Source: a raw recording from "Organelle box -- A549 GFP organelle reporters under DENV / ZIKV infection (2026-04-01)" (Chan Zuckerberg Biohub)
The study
Live A549 human lung adenocarcinoma cells, each well carrying one GFP-tagged organelle marker (SEC61B, TOMM20, EEA1 or CLTA), were imaged every 6 h on a spinning-disk confocal, uninfected or infected with dengue or Zika virus, with two replicate wells per condition.

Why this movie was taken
It is one of 17 dengue fields with the EEA1 marker (wells C3, C4; this one is C3), in a collection that also has 17 Zika and 16 uninfected fields. It was not chosen for what it shows and may be uneventful. Left: GFP-EEA1, a marker for early endosomes, as a maximum projection that may not span the cells' whole depth; gamma 0.7, fixed contrast, brightest parts can saturate. Right: label-free phase of the same field, one plane. Scale 0.352 µm per pixel. Only 4 frames, at 0, 6, 12 and 18 h after the first; filming began a few hours after virus was added, dose not given. No channel reports which cells are infected. Cells can move, divide or detach unseen between frames. No bleaching, drift or focus correction was added.

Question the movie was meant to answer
Do the EEA1 signal and the cells' number, shape or appearance in phase change over 18 h in a dengue-exposed well, and if so, how?

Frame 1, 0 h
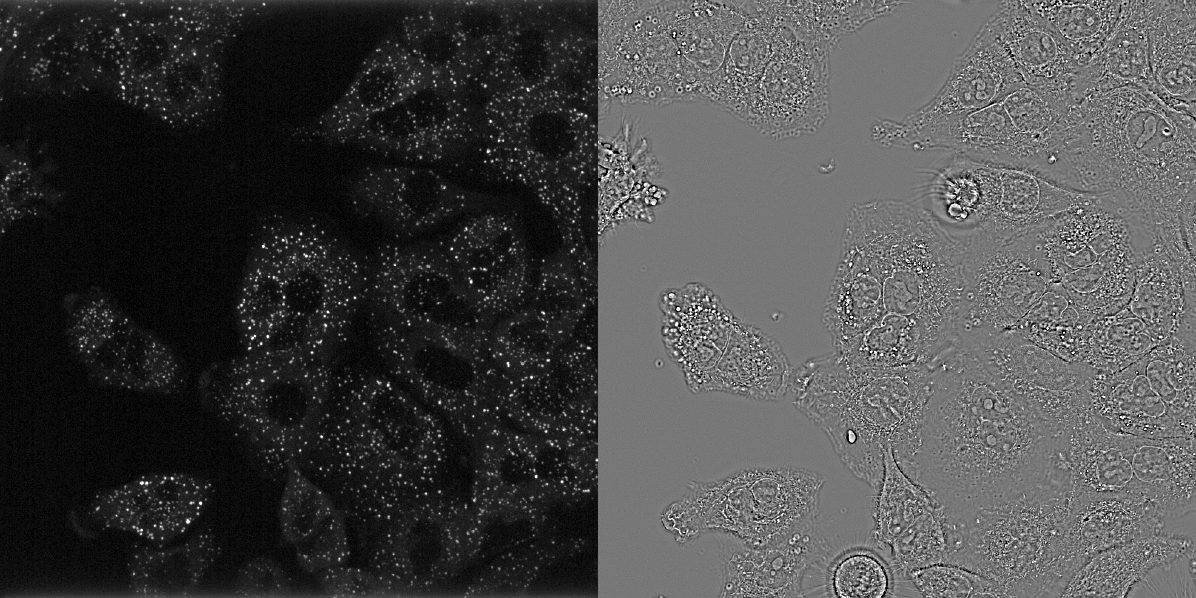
These A549 lung epithelial cells take up membrane and cargo in endocytic vesicles, which fuse into early endosomes. There EEA1, held on the membrane by Rab5 and the lipid PI3P, tethers vesicles together before cargo is recycled or sent on toward lysosomes. In other work, dengue enters largely through clathrin-coated pits, passes through these compartments until acid triggers membrane fusion, then replicates on the ER. Since filming starts hours after virus was added, much of the first entry wave has probably passed; the experiment can therefore mainly ask whether later infection alters the endosomes or the cells' health.

For now the endosomal system looks intact. GFP-EEA1 sits in many small, separate puncta scattered through the cytoplasm over a weak cytosolic haze, with nuclei standing out as dark areas, and no large swollen or collapsed clusters dominate. Cells differ in puncta brightness, which may reflect reporter expression as much as endosome load. In phase, most cells are flat, adherent islands with clear nuclei and nucleoli, bordering open substrate. One smooth round cell at the lower edge could be mitotic or detaching; another compact, refractile cell beside the upper island may be dying. A few cells are heavily granular or vacuolated, but nothing here identifies infection.

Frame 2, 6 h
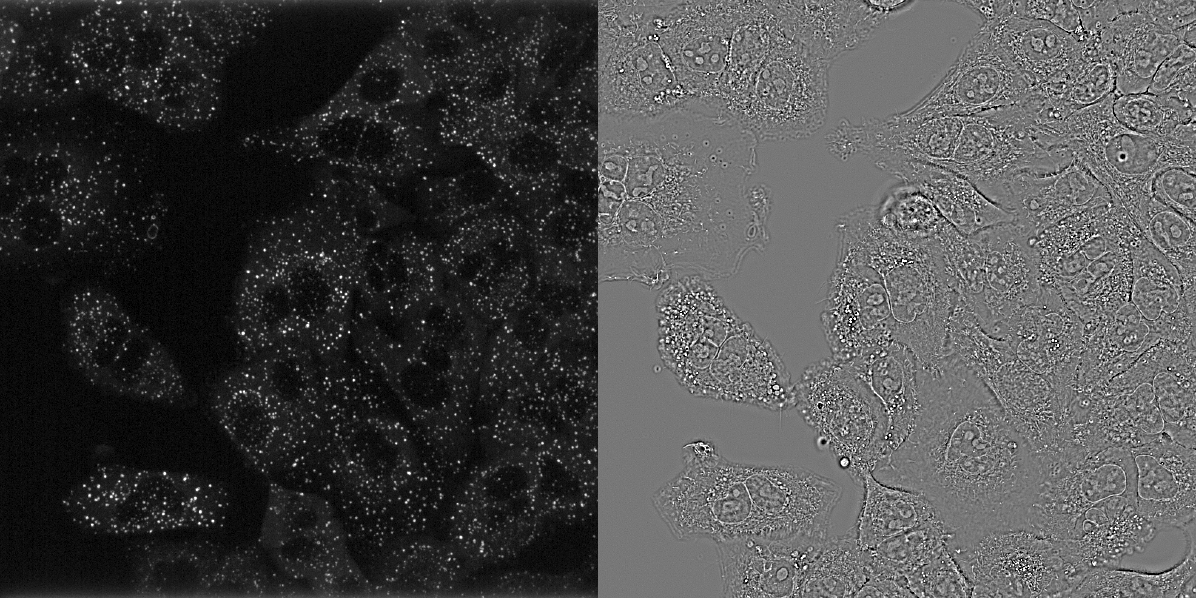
The cells spend these six hours spreading and filling space, with no visible collapse of their early endosomes. At the left border, where only a ruffled, knobbly margin was in view, a broad, thin sheet with several nuclei pressed together now covers formerly bare substrate. Actin-driven protrusion probably carried it in from outside the field. Its EEA1 puncta are as bright as those elsewhere but gather around the nuclei. At its ruffled front EEA1 outlines one oval ring, about 3 by 5 µm, with a matching outline in phase, probably a macropinosome formed as a ruffle folded back and sealed. EEA1 rings of this kind also occur in uninfected fields of the collection. The main island is more tightly packed, through migration, division or both.

The round cell at the lower edge is gone and flat cells occupy its area, which fits completed mitosis but does not exclude detachment. A refractile, rounded cell persists beside the upper island, still possibly dying. The isolated pair on the left stays attached but looks more granular.

Across the field, EEA1 remains in small, separate puncta of unchanged typical brightness, so endosomes still recruit it; the lower-left cell's puncta are brighter than before. Infection may be absent, early or simply not altering EEA1.

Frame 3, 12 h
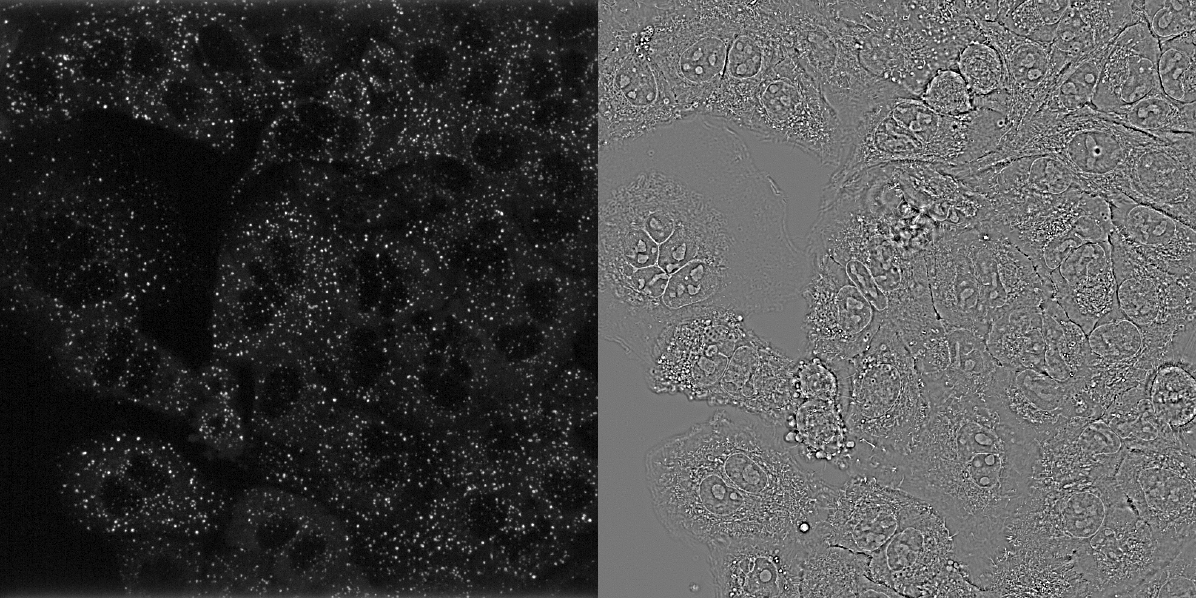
The cells keep spreading, joining up and probably dividing, and their early endosomes stay intact. The upper-left island has met the main one, closing the gap between them, and the lower-left binucleate cell has flattened, spreading its EEA1 puncta around its nuclei. The left-hand sheet now looks like one giant cell, with several nuclei packed together inside a granular centre and a very thin lamella, and it now abuts the granular pair. Failed cytokinesis or fusion may have produced it; in other work A549 cells become giant and multinucleate under drug stress, without any virus [PMC6199859].

The refractile cell beside the upper island has become a cluster of granular fragments, strengthening the case for death. Next to the granular pair, where a flat cell lay before, two compact lobes joined at a waist bleb at their margins yet still contain EEA1 puncta. Blebs occur in cytokinesis and spreading as well as in apoptosis [PMC6391022], and a similar blebbing two-lobed pair appears in an uninfected field, so division is at least as likely as death. Two small rounded neighbours in the upper island may be new daughters, and a rounded cell at the right border may be in mitosis.

Elsewhere EEA1 remains punctate, without consistent swelling, clustering or dimming. An uninfected field also holds a compact, refractile granular body, so one such death need not be dengue's doing.

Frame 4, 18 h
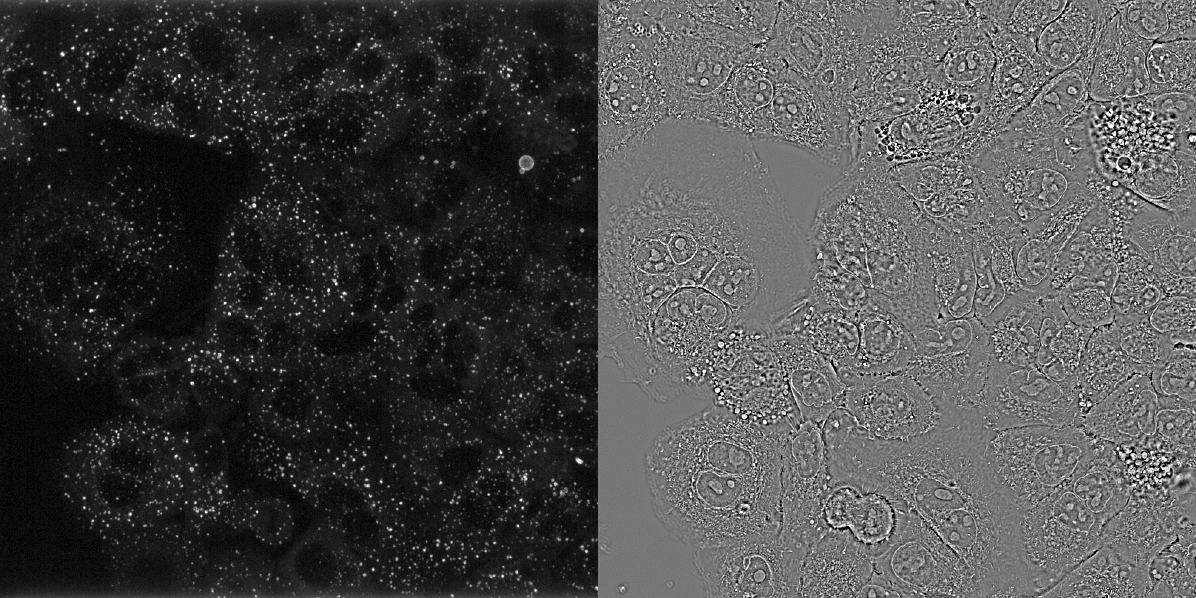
The monolayer keeps dividing and closing up while individual cells deteriorate, and most early endosomes still recruit EEA1. Near the lower edge, two rounded halves joined at a waist are probably daughters in cytokinesis. Flat, nucleated cells now occupy the place of the blebbing pair, which fits daughters re-spreading after division, and flat cells likewise lie where the rounded cell stood at the right border. The giant cell's nuclei have shuffled around one another but remain clustered. The granular fragments beside the upper island no longer stand out, so they have been cleared, engulfed or shed.

Three coarse, vesicle-packed patches now stand out. In the upper island, dark vesicles about 2–3 µm across rim a cell whose nuclear region still looks intact, so it is probably vacuolated or lipid-laden rather than dead; an uninfected cell shows a similar rim. The two on the right are dense masses of refractile vesicles with few EEA1 puncta, probably dying cells or debris lying on living ones. At the upper-right mass, EEA1 outlines a bright sphere about 5 µm across, perhaps a swollen endosome, macropinosome or phagosome, though a bleb from a dying cell is possible. Uninfected fields contain EEA1 rings too, so the ring alone does not point to dengue.

Elsewhere puncta remain small and separate. Over 18 h, then, the field shows growth with local damage but no general endosomal remodelling, and no marker shows whether the damaged cells were infected.

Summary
A549 cells sort internalised cargo through early endosomes, where EEA1, recruited by Rab5 and PI3P, tethers vesicles before fusion. At 0 h, EEA1 marked many separate puncta in flat cell islands beside open substrate. By 6 h a multinucleate sheet had spread in from the left, with one EEA1 ring at its ruffled front, and flat cells occupied the place of a round one. By 12 h the upper islands had joined, the refractile cell had become granular fragments, and a two-lobed pair was blebbing. At 18 h flat cells lay where that pair had been, another two-lobed cell was probably in cytokinesis, and three coarse, vesicle-packed patches had appeared. Spreading, migration and probably division therefore filled much of the gap while a few cells deteriorated. Puncta stayed small and dispersed throughout, so most cells kept the machinery that recruits EEA1. Dengue passes through early endosomes on its way to fusion in late ones [PMC2592694], but neither entry nor replication was visible here.

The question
The movie answers partly. EEA1 shows no general swelling, clustering, dimming or loss: typical punctum brightness stays level in all four frames, and puncta per cell-covered area change by about a tenth or less, without a trend. The lower-left cell brightened at 6 h and returned to its starting level by 18 h as it flattened. Large EEA1 rings are rare, one at 6 h and one at 18 h, and uninfected fields have them too. Cells become more numerous and crowded: bare substrate falls from roughly a quarter of the field to a tenth, and visible nuclei rise from about 40 to about 65 by rough count, though inward migration and division cannot be separated. Three uninfected fields also fill in. In phase, most cells remain flat and nucleated, with fragments at 12 h and coarse patches at 18 h. At 18 h, large refractile masses were more extensive in three dengue fields, this one included, than in three uninfected ones, which nevertheless held a fragmenting body. That is a hint of dengue-associated damage, not proof: the fields are few, some share a well, and infected cells are unmarked.

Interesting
1. The left-hand giant cell holds several nuclei pressed together from 6 h on; they rearrange but stay clustered through 18 h. It could arise by failed cytokinesis or fusion. I am fairly sure it is multinucleate, but not of its origin. Membrane and DNA dyes with imaging every few minutes would show which, and counts in uninfected wells would test any link to dengue.

2. The coarse vesicles of the upper-right mass at 18 h mostly lack EEA1, apart from one sphere about 5 µm wide. They might be late endosomes, lysosomes, lipid droplets or death fragments; the sphere might be a macropinosome, phagosome or bleb. Unlike the oval ring in the 6 h ruffle, it sits in a deteriorating region, so the two may differ in origin. Confidence is low. Z-stacks with LAMP1, a lipid dye, dextran and annexin V would discriminate.

3. The blebbing pair at 12 h seems to be replaced by flat cells at 18 h, so blebbing probably reflects mitotic exit, not death; an uninfected field shows a similar pair. Confidence is moderate, because neighbours could have moved in. Frequent imaging with histone and caspase reporters would decide.

